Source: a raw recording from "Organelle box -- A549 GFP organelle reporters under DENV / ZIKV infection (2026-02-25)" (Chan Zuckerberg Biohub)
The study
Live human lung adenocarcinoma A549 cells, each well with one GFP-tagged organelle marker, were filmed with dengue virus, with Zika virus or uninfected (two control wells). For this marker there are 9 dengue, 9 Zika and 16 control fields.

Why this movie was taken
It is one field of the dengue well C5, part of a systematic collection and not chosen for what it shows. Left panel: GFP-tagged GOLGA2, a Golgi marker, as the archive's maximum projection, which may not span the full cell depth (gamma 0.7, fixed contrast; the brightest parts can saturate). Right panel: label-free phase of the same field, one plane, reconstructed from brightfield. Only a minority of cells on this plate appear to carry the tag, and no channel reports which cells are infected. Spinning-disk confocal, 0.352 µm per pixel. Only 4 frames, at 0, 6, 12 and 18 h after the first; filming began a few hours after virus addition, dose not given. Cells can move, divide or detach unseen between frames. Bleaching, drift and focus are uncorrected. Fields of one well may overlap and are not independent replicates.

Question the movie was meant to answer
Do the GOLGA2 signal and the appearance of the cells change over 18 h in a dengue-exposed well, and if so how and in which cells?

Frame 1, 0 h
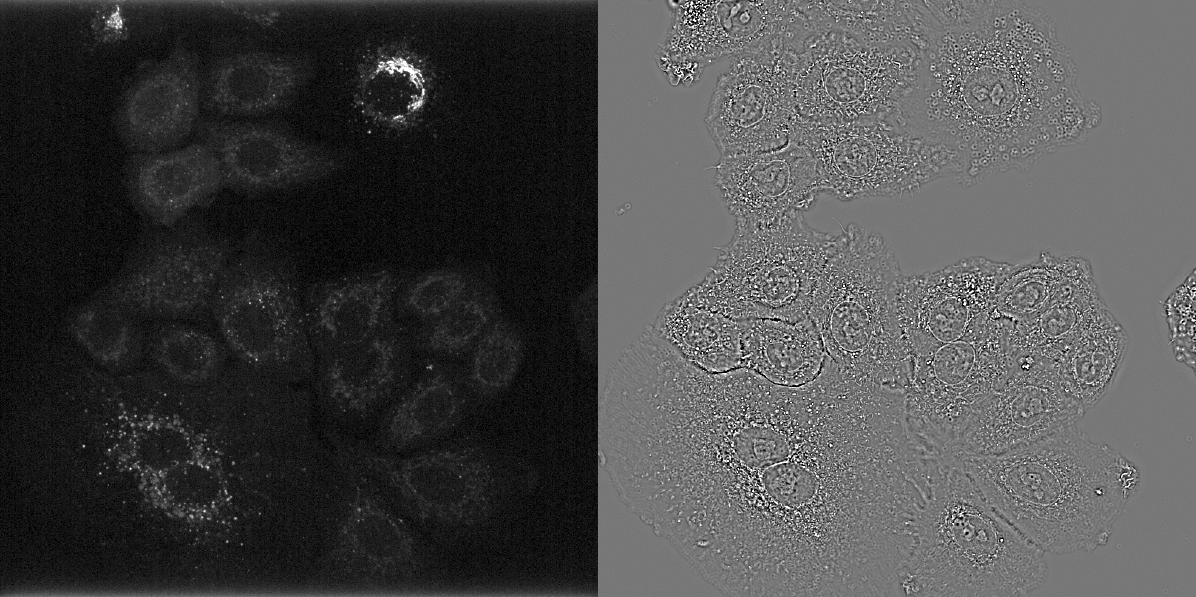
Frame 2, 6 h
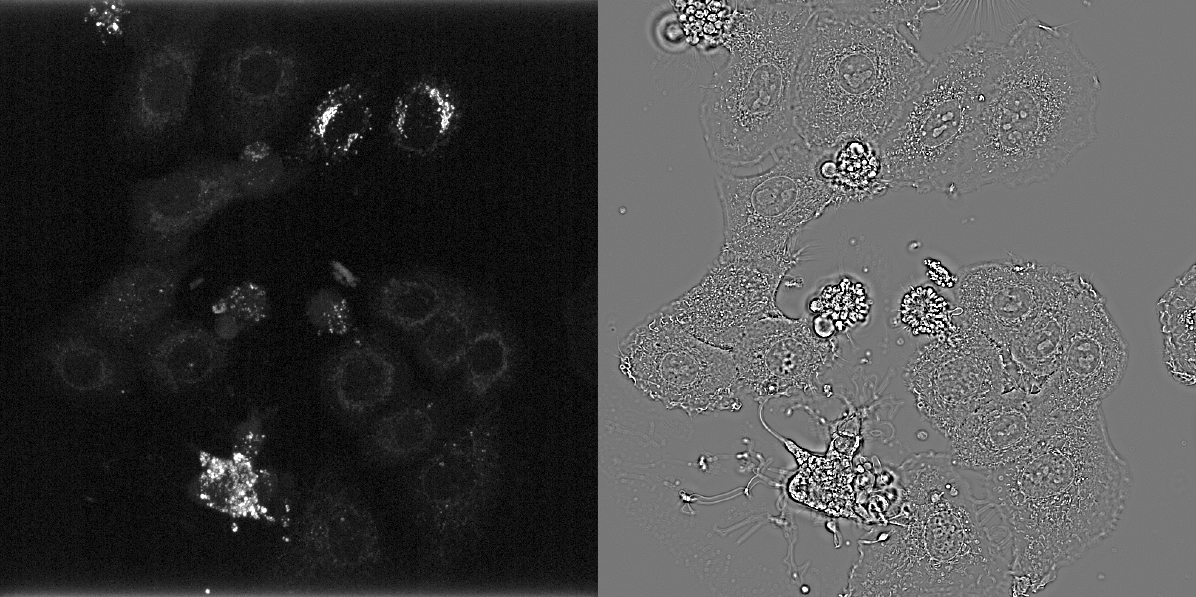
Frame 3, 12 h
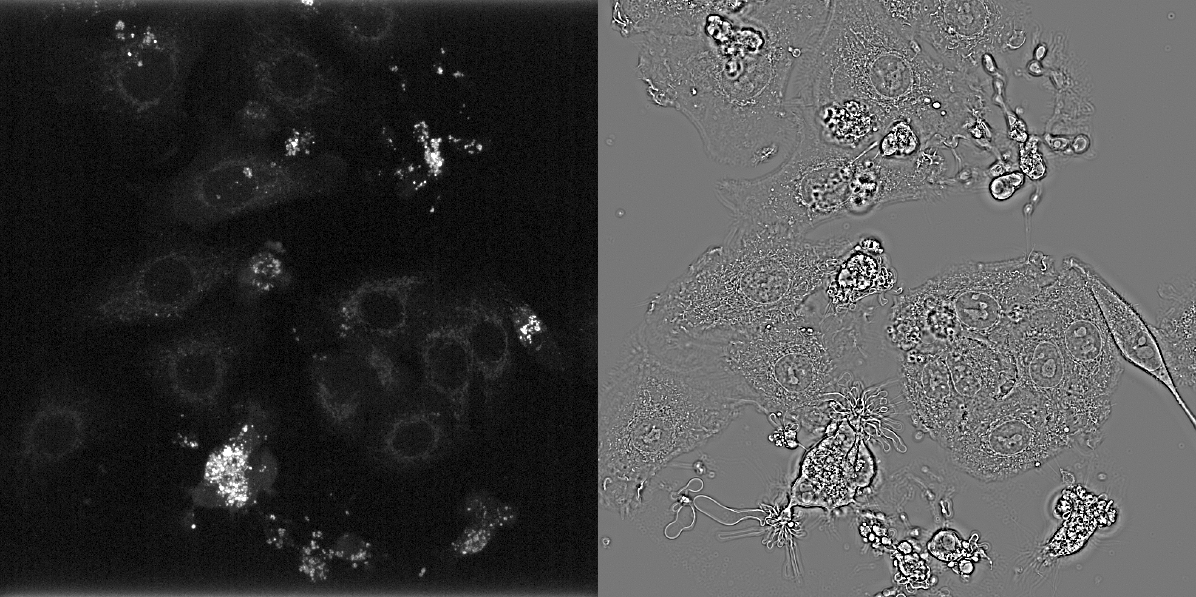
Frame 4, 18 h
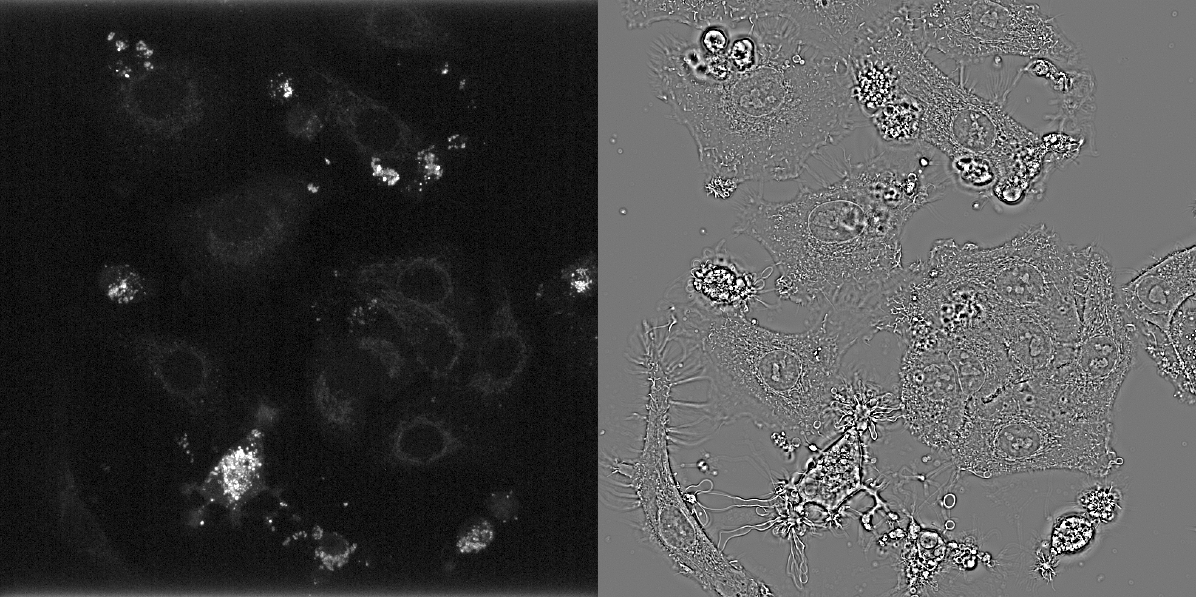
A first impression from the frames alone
Corpse-like bodies stay with living cells while their specks dim. A dying cell sits at the island margin at 6 h. At 12 h a granular body lies within the island outline with clustered specks; at 18 h a body is still seen in phase but the specks are dimmer and scattered. Dark vesicular bodies also lie beside the nucleus of the upper-island survivor at 18 h, while its fluorescence is nearly free of specks. Loose corpses, such as the giant remnant, stay bright over the same period. This contrast fits engulfment followed by acidification and digestion, since acidic phagosomes quench GFP and destroy cargo. If dying cells were infected, such uptake could remove virus or deliver it to neighbours. Corpses resting on top, or focus change, would look partly similar.

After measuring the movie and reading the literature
Dead cells lying within neighbours sometimes lose glow
In virus-exposed wells, dying cells come to lie within the outlines of living neighbours, but only 2 of 6 that could be followed clearly lost their green glow in the last six hours, so swallowing and digestion by the neighbours is possible but not shown.

What cannot be shown comes first. No z-stack, membrane, acid or viral marker is available, so enclosure, digestion and infection are untested. The comparison that could be run, bodies within outlines against free corpses, gives strong fading in 2 of 6 against 0 of 11 (p about 0.11): suggestive only.

The bodies themselves are real. At 6 h a rounded granular cell with bright specks sits at the edge of the right-hand island. At 12 and 18 h granular bodies lie within the outline, with specks on their granules. That body loses about 45% of its speck signal from 6 to 12 h but only 12% from 12 to 18 h, and a wider zone loses none in the second interval. The giant remnant, offered as a stable comparison, is clipped and loses about a fifth per interval. The upper survivor has few specks beside its nucleus at 18 h, but a bright one lies in a fragment at its edge, so displacement is a fair account.

The best case is elsewhere. In a Zika field a bright corpse at a margin at 12 h is followed by a compact round body against a living nucleus at 18 h, with 10-15% of the specks left and none above peak 15 within 130 px, while a free corpse there brightens 1.57-fold. Yet minor specks in adjacent living cells vanish too, so local focus or missed depth could contribute. In DENV_8 a body falls to 3-13%, but new faint clusters nearby may be displaced material, and a corpse at the frame edge also falls to 0.54. In DENV_1 one body fades weakly, one may brighten, and two corpses that end on or against cells keep 0.99 and 0.68. Overall bleaching is not the cause. Pairs were picked by hand, unblinded, 6 h apart, in one well per virus.

I favour ordinary uptake and quenching for at least one body, about 50%. Corpses resting on or between cells and leaking are the main rival. Uninfected fields had too few corpses to test virus dependence.

The record reports none of this and has no paper. The nearest paper opened shows that cell lines, lung epithelium included, engulf dead cells of their own kind (PMC6695441); another shows eGFP quenching in corpse phagosomes (PMC11024195). What remains new is at most an example in flavivirus-exposed A549 cells. A z-stack with a membrane dye, an acid-resistant red tag and a viral antigen stain would decide it.

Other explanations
1. Corpse on top of, or wedged between, flat cells, losing GFP by rupture and leakage: about 25%. For: one phase plane, 6 h gaps. Against: 0 of 11 free corpses lost 80%, though some lost a third to a half.
2. Wrong pairing, displacement or shedding of the bright part: about 20%; leading account for the upper survivor and possible in DENV_8.
3. Focus or projection depth: about 5% as the sole cause. The free ZIKV_7 corpse brightened, but the projection may miss depth locally.
4. A living cell's own vacuoles or autophagic bodies: low for the island and ZIKV_7, where a corpse was at the margin first; open for the survivor's dark vesicles.
5. Entosis of live cells: low here, as the bodies look dead beforehand; one uninfected movie has two live-looking cells that come to lie in a giant cell's outline.
6. Bleaching or display: unlikely; diffuse signal flat, gamma undone.

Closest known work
Nearest opened: PMC6695441 (passages): 21 normal cell lines engulf heat-killed cells of the same line, including BEAS-2B lung epithelium (11.5%); same homotypic uptake; differs in no virus, no A549 in passages read, fixed after 5 h.
PMC11024195 (passages): eGFP quenched in acidic corpse phagosomes; dedicated ratiometric probe and phagocytes.
PMC3485219 (passages): acidification in a non-professional phagocyte (smooth muscle).
PMC7448217 (passages): airway epithelial cells ingest apoptotic cells; no virus.
PMC5505699 (passages): live-cell entosis in adherent bronchial cells; no virus.
PMC10837083 (not opened, abstract): epithelial cells engulf Salmonella-infected neighbours.
PMC12282190 (not opened, abstract): apoptotic-body-mediated transmission of African swine fever virus in macrophages.
What is left as new: at most an uninstructed example in flavivirus-exposed A549 cells, 2 bodies in 2 fields, mechanism unseen.

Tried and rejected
Automatic segmentation with enclosure score: rejected, contours followed whole cells. Giant remnant as stable control: rejected, clipped and losing about a fifth per interval. Random apertures in uninfected cells: median 222-422, 90th percentile 1068-6459 as living Golgi falls inside, so this null cannot identify dim bodies. Aperture size: excluded for ZIKV_7 and DENV_8, not for the upper survivor. Same-field free corpses and relocation search: favourable in ZIKV_7, mixed in DENV_8 and DENV_1. DENV_8 top-right body: not linked. Bleaching: rejected.

